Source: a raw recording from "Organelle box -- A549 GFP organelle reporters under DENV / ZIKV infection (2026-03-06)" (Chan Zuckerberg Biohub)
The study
Live A549 human lung adenocarcinoma cells, each well carrying one GFP-tagged organelle marker, were imaged in 3D every 6 hours on a spinning-disk confocal in two uninfected wells, one Dengue-infected well and one Zika-infected well.

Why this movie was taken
It is one field of uninfected control well B1, part of a collection that allows organelle markers to be compared with and without infection. Nobody chose it for what it shows, and it may be uneventful. Left: GFP-tagged MAP4, a marker for microtubules, as a maximum projection that may not span the cells' whole depth. Right: label-free phase reconstructed from brightfield, one plane of the same field. There are only 4 frames, at 0, 6, 12 and 18 h after the first; the archive says filming began a few hours after virus was added to the infected wells. Scale 0.353 µm per pixel. Fluorescence is reduced in size and shown with gamma 0.7 and fixed contrast; the brightest parts can saturate. Bleaching, drift and focus were not corrected. Cells can move, divide or detach unseen between frames. No nuclear or membrane channel is shown.

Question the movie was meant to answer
Without virus, what do the MAP4 signal, cell shape and cell coverage look like over 18 h, and does anything change?

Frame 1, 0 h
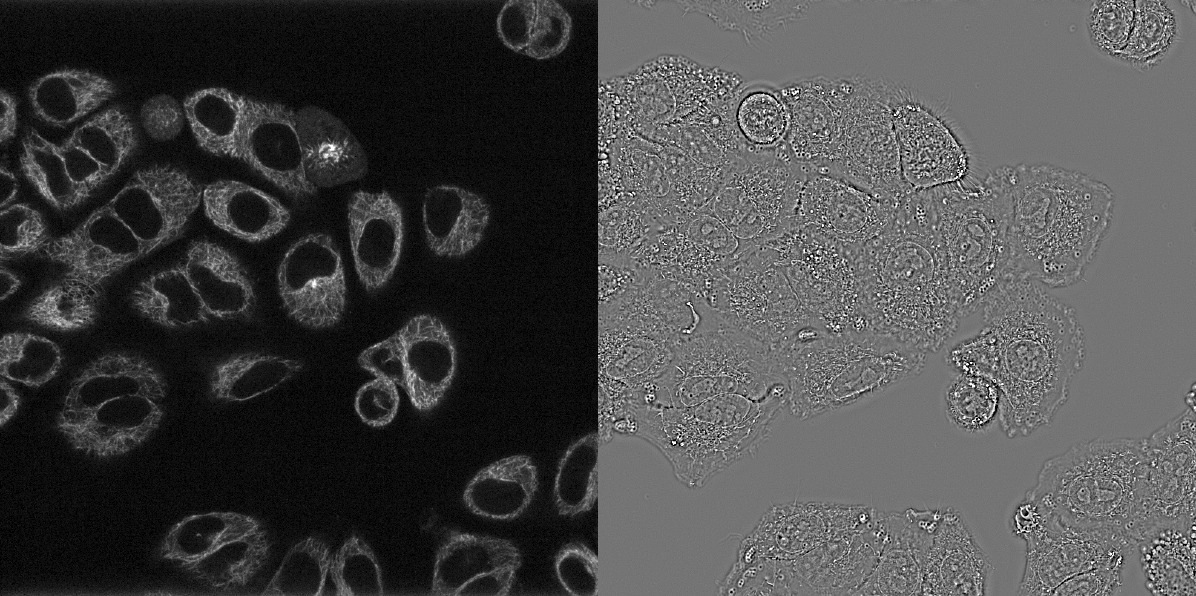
These A549 cells, an epithelial line from a human lung tumour, are growing as cohesive islands, and the GFP marks MAP4, a protein that binds along microtubules and stabilises them. In interphase, microtubules give the cell tracks for organelle transport and help set its shape; at mitosis the array is dismantled and rebuilt as a spindle. Dengue and Zika viruses are known to rearrange the cytoskeleton around their replication sites, so this virus-free well shows what growth and division alone do to the network.

Most cells are in interphase, with fine MAP4-decorated filaments wrapping nuclei that exclude the marker. Phase shows neighbours touching in a nearly continuous sheet with bare substrate around it, while MAP4 leaves gaps between them, so the thin cell margins are either poor in microtubules or outside the projected depth. One cell at the island's upper edge has lost its filament network and holds a bright cluster of short fibres in a diffuse haze of MAP4, which fits early mitosis, probably prometaphase. Another has a bright spot in a dent of its nucleus, likely the centrosome. The small, dim round cell nearby could be mitotic or dying, and the rounded pair at the upper right may be recent daughters.

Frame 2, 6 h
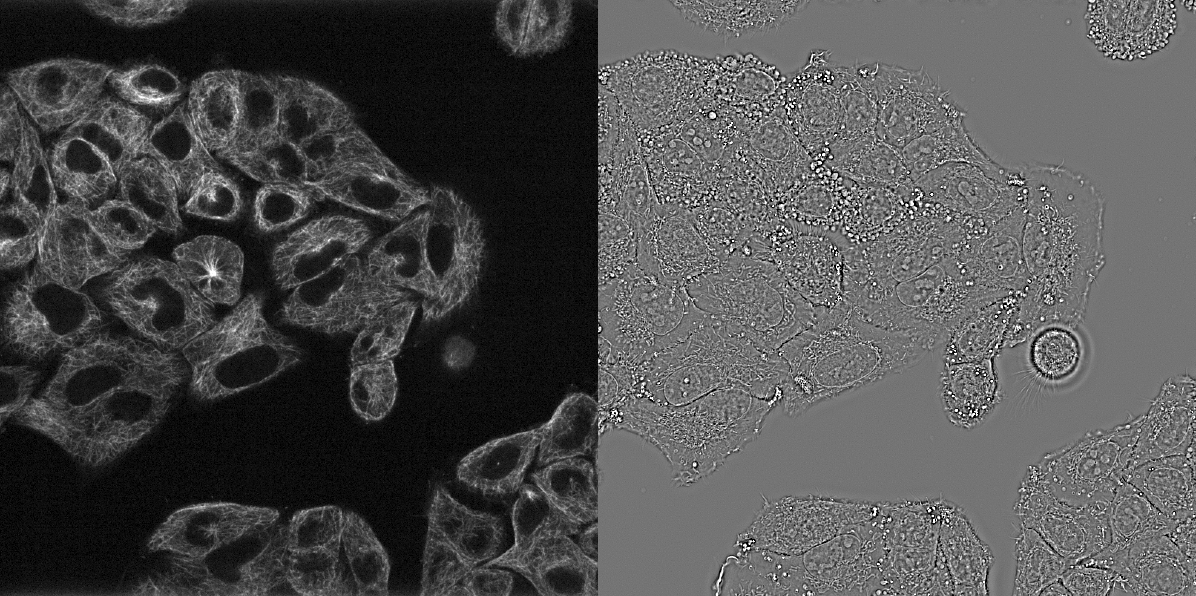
The culture keeps proliferating, and its spread cells carry full interphase arrays. The prometaphase-like cell at the island's upper edge is gone; flat cells with several smallish nuclei and a filament network now fill that region, so it probably divided and its daughters rebuilt their microtubules. The small round cell nearby is also gone, probably respread or divided, though a six-hour gap hides which. At the island's right side, a spread cell has apparently rounded up, with fine radial processes resembling retraction fibres and dim, diffuse MAP4, which favours mitosis over death. One central cell focuses its microtubules into a single bright aster, either a strong interphase centrosome or early spindle assembly.

MAP4 filaments now reach most cell borders, yet phase shows little change in the island's outline. The network therefore probably did not expand; the projection now likely captures more basal microtubules. This corrects my suggestion that the margins might be poor in microtubules.

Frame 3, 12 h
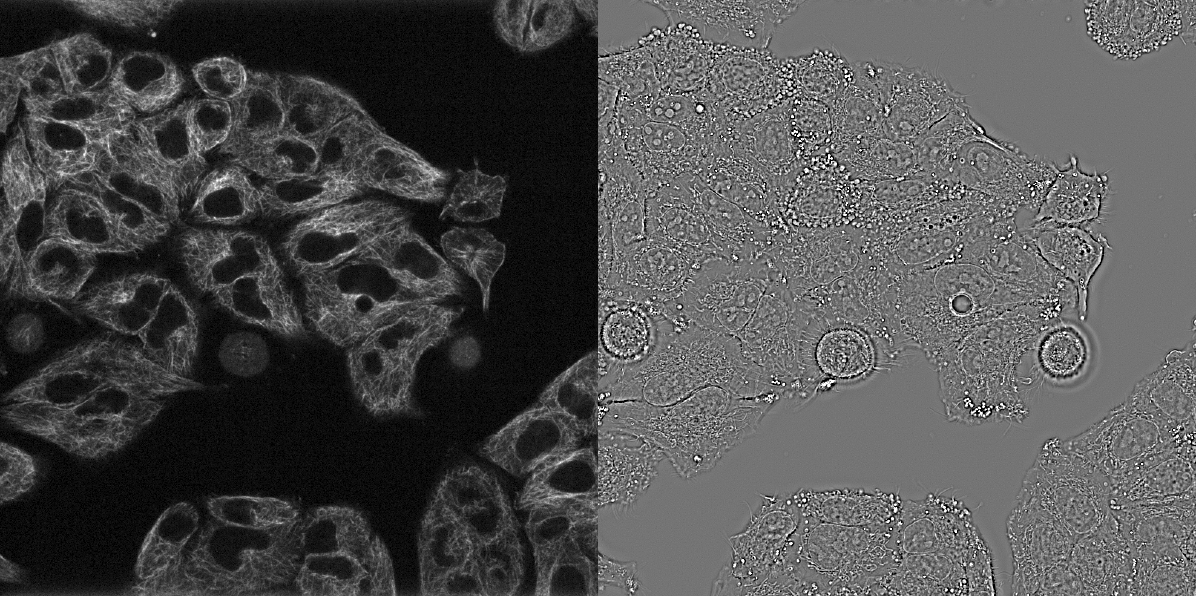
The culture is still dividing, and its microtubule arrays are being taken apart and rebuilt cell by cell. Two more cells have rounded up near the island's lower margin, one where a spread cell with an oval nucleus lay at 6 h. Both hold dim, mostly diffuse MAP4 with short spindle-like streaks, which favours mitosis. In other cells mitotic phosphorylation lowers MAP4's affinity for microtubules (PMC7479186), which could add to the haze.

At the island's free edge, the broad cell has been replaced by two small angular cells with filament networks, probably daughters respreading, while a round cell sits beside them, almost where one was at 6 h. If it is the same cell, it is stalled in mitosis or dying, so my mitotic reading is less secure; alternatively, the first divided and the broad cell rounded up. Its MAP4 shows no clear streaks, but the projection covers only part of this tall cell's width, so a spindle could be missed.

The aster is gone and two neighbouring interphase cells lie there, consistent with division but untraceable. The two compact cells at the island's tip have apparently spread, rebuilding broad arrays. The islands are also starting to join: the gap to the group above has closed, with thin margins now touching.

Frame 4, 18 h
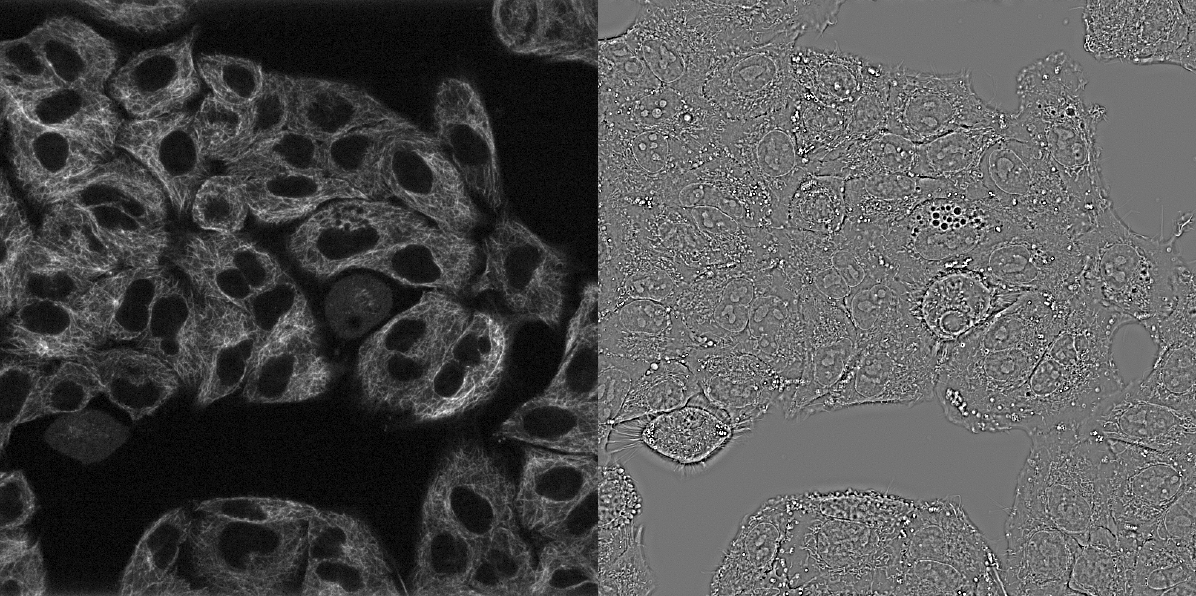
The culture keeps cycling and is now closing its gaps. The two small angular daughters at the island's free edge have flattened and rebuilt dense MAP4 arrays around single nuclei. Phase shows one of them, together with the broad cells at the island's tip, meeting the neighbouring island by thin margins around a small remaining hole. The field is now about 83% covered, up from about 72% at 12 h, the largest rise of any interval; spreading probably does most of this, with daughters and cells entering from the field's edge contributing.

All three round cells from 12 h are gone. Two spread cells sit where the larger one was, probably its daughters. Near the one beside the angular cells, spread cells with filament networks and paired or lobed nuclei have appeared, so my suggestion that it was stalled or dying is weaker, although it could have detached.

New cells have rounded. One central cell is probably traceable by a large vacuole seen at 12 h and 18 h; its filaments have given way to diffuse MAP4 with a streaky patch, probably a spindle. A lens-shaped cell held by retraction fibres, its MAP4 now diffuse, lies within the area a spread cell occupied at 12 h, so it is probably rounding up to enter mitosis.

Another cell has gathered droplets or vacuoles beside its nucleus, with MAP4 weaving around them. Otherwise, interphase networks stay unchanged without virus.

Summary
These uninfected A549 cells keep dividing and spreading as cohesive islands. Each cell alternates between a filamentous interphase microtubule array, marked by MAP4, and a dismantled or spindle-like state when it rounds.

At 0 h, most cells had fine filaments around their nuclei, and one edge cell held a prometaphase-like cluster. By 6 h, spread cells with filament networks filled its place, and another cell had rounded on retraction fibres at the island's free edge. At 12 h, three round cells with dim, diffuse MAP4, two with spindle-like streaks, were present beside two small angular cells, probably daughters respreading. By 18 h, the three were gone, the angular cells had flattened with dense arrays, and two new cells had rounded or were rounding.

Cell spreading, probably with added daughters, joined the main island to the group above by 12 h and to its neighbour across the remaining gap by 18 h. No anaphase or cytokinesis was caught, so mitosis and parentage are inferred from shapes six hours apart.

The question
The movie answers it partly. Without virus, interphase cells keep filamentous MAP4 networks with dark nuclei in all four frames, with no general collapse or bundling. Cell shape changes mainly through rounding and respreading, seen best from 6 to 18 h. Coverage in phase rises throughout, from about 63% to 67%, 72% and 83% of the field, fastest after 12 h; cells crossing the field's edge contribute.

MAP4 overlay grows from about 45% to 73% of the cell-covered area between 0 and 6 h, then holds near 70%. This probably reflects projected depth, because the main island's outline barely moved and a Dengue-well field shows a similar jump, whereas a field in the other uninfected well loses MAP4 as its cells spread, apparently going out of focus. Saturation is negligible, but varying depth and focus prevent a reading of MAP4 levels. Division rates and cell loss cannot be judged from one field and four frames. Any virus effect needs matched infected wells: coverage also rose in one Dengue and one Zika field, so growth alone is not a sign of being uninfected.

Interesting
1. One central cell gathers droplets beside its nucleus at 18 h; smaller dark spots lie near there at 12 h. They could be lipid droplets or swollen endosomes growing over hours. I am confident of the cluster, not its identity. Lipid dye and a lysosome marker would distinguish them.

2. A vacuole-bearing cell at 12 h is probably the round, mitosis-like cell at 18 h. If so, a large vacuole does not block mitotic entry, though it could displace the spindle. Confidence is moderate; imaging every few minutes with a DNA dye would test this.

3. Several cells show paired or lobed nuclei, notably at 18 h in the lower part of the main island. They could be binucleate after failed cytokinesis, irregular tumour nuclei, or daughters whose border is unseen. Confidence in binucleation is low. Membrane and DNA labels with lineage tracking would decide, and would show whether it is common in uninfected A549 cells.

